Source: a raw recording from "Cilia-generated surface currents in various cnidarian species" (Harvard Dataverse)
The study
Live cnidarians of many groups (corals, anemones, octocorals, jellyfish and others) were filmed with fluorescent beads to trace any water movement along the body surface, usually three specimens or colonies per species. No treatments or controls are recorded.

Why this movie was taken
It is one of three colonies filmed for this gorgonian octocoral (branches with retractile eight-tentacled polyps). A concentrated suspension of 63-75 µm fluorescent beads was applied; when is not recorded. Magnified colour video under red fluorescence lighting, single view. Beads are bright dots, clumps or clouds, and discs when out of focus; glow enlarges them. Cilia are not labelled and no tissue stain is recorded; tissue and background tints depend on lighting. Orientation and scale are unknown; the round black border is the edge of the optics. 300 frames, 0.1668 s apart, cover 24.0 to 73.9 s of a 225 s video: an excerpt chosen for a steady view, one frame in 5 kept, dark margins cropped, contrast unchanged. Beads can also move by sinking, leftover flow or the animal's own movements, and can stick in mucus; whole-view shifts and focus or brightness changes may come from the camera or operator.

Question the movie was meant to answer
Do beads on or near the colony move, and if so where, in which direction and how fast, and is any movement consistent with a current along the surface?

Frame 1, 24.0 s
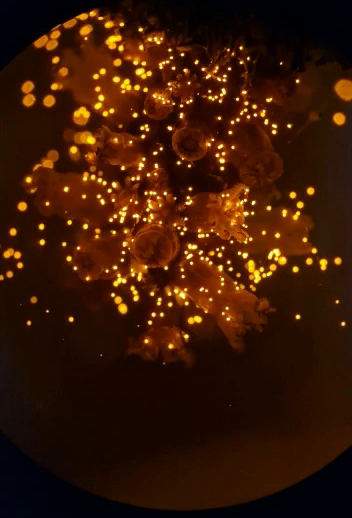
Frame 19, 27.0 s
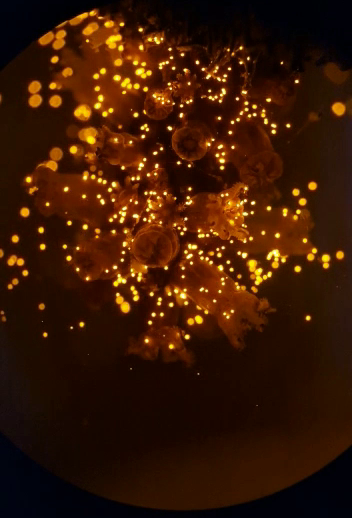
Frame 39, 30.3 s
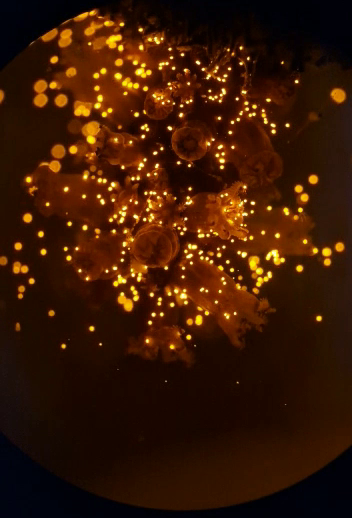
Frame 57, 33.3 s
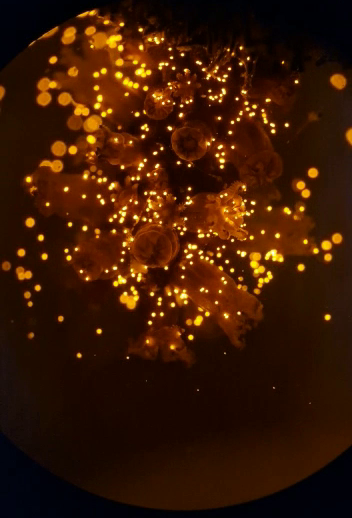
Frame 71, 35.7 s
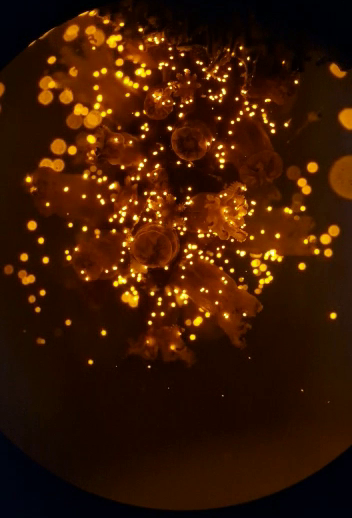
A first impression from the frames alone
One sharp bead glides over a polyp column into the crown while the beads seated around it stay put. Seen: a bead as sharp as its seated neighbours travels about seven apparent bead widths toward the crown in about 14 s, then slows and lights the tentacle tissue. It is the clearest candidate for transport along the surface. Known: in black corals, epidermal ciliary flow runs toward the mouth and tentacles (PMC13319206). Inference: weak ciliary or mucus transport of a bead that did not stick, or slow passing water. Its path crosses the column axis and lies near the direction of the outside stream, so the cause is open.

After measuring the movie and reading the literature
A drifting bead reaches a gorgonian polyp's tentacles
One bead out of 67 really does slide across a gorgonian polyp into its tentacles, but it goes roughly the way the leftover water is drifting and ends up held by a tentacle, so it gives no good evidence of a current made by the animal's surface.

What could not be tested comes first: bead height, cilia in this colony, a dead column, and the rest of the 225 s video. The cause is therefore inferred.

What is seen: 1 bead of 67 followed on six columns crosses one polyp column and ends in its crown. It moves 22 px in 13.7 s, some 400 times the jitter of a seated bead, in a view that shifts by 0.15 px or less. Excerpting and frame-skipping could not create this path. It stays as sharp as seated beads, so it lies near their depth, but touching is not shown.

The contrast with still neighbours is overstated. The bead just upstream starts with it at about 70% of its speed, then stops. Another creeps downward, and one goes slightly the opposite way. Well-matched tissue patches on the column shift 0-1 px, so stretching of the column does not carry it.

The water is moving. The nearest free beads upstream and downstream travel at 0.35-0.66 px/frame in broadly the same direction, and one speck crosses the same column at 0.31 px/frame. The bead's 0.15-0.41 px/frame fits that range. Its estimated speed also lies below the permitted sinking rate. Columns on the left, whose crowns point elsewhere, show no crownward shift. Two sister colonies gave no convincing repeat, though only one region of each was inspected closely.

Some measurements go against simple drift. The bead doubles its speed in frames 43-55 while the nearest free beads slow, although two farther ones speed up. On this column, downstream and crownward nearly coincide, so direction alone cannot decide. A second bead briefly moves with it, as a patchy mucus layer might allow.

At frames 53-58 the crown beside the bead folds inward in under a second, the only burst there in 300 frames. The bead barely moves during the fold. By frame 95 it lights a tentacle and stays with it to the end. A second polyp folds inward at frames 95-99, swinging a bead inward. The end of the journey looks like tentacle handling; that the bead triggered the fold rests on one coincidence.

The nearest paper is the source itself, which reports no surface currents in Guaiagorgia, shows an unciliated surface in G. anas, and stresses muscular polyp movement. The black-coral paper concerns a ciliated hexacoral. Passive capture from passing water is the expected feeding mode of many gorgonians.

Conclusion: real motion of one bead, best read as residual drift, perhaps with sinking, followed by tentacle handling. It gives no good evidence for a surface current.

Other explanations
1) Epidermal ciliary transport: about 0.03. For: crownward motion of one sharp bead, and a second bead that starts with it. Against: unciliated surface and negative bead tracing in this species in the paper; neighbours that stop or go the other way; medians near zero on left-side columns whose crowns point elsewhere, -0.01, +0.61, -0.01 px for left, left-lower, upper-left.
2) Column stretching: about 0.01. Tested: well-matched tissue patches shift 0-1 px; poorly matched patches near the bead are uninformative.
3) Sliding mucus: about 0.06. For: an adjacent bead moves alongside for 25 frames. Against: it stops and another goes the opposite way. Mucus is not labelled.
4) Bead floating above the column rather than on it: not excluded, and a version of the best explanation.
5) Sinking or rolling on a slope: possible contributor; slope unknown.
6) Tentacle pull from the start: about 0.05. Crown frame difference stays at baseline until the fold, but small unresolved crown motion or suction is untested.
7) Artefact: tracking, drift and splice excluded. Frame-skipping (1 in 5) cannot create a 22 px path sampled at under 1 px per frame; it does blur the timing of the fold. The view is one projection, so height is lost.

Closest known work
Nearest: PMC13111671 (opened): same species, beads and dataset; no surface current, no surface cilia. What is left as new is only the path of one bead and the tentacle fold beside it, not described in the passages read.
PMC13319206 (passages opened): black corals have dense cilia, with flow up to the mouth and out to the tentacles. Differs: a hexacoral, so not a valid analogue.
PMC10038146 (passages opened): many gorgonians are thought to depend on passive suspension capture. Same in kind: passing flow delivers particles. Differs: models and plankton, other species.
PMC8795188 (abstract only): stony coral polyps examine and adhere to microplastics.

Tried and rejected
Camera drift or splice: rejected. Column axis by PCA of thresholded tissue: gave -2 deg, contaminated by other tissue, not used; by eye about 39 deg, so the net path is about 20 deg off axis. Whole-frame burst detector: mostly found free beads, no event rate. Crown-box burst count with beads masked: 13 bursts in 6 boxes, 2 of them strong; most weak ones were not checked by eye and may be moving beads. Tissue patch matching near the bead gave low or edge-limited matches and was not used; the same test failed to match the tissue before and after the visible fold, as expected for a real shape change. Literature searches for tentacle folding gave no direct match.

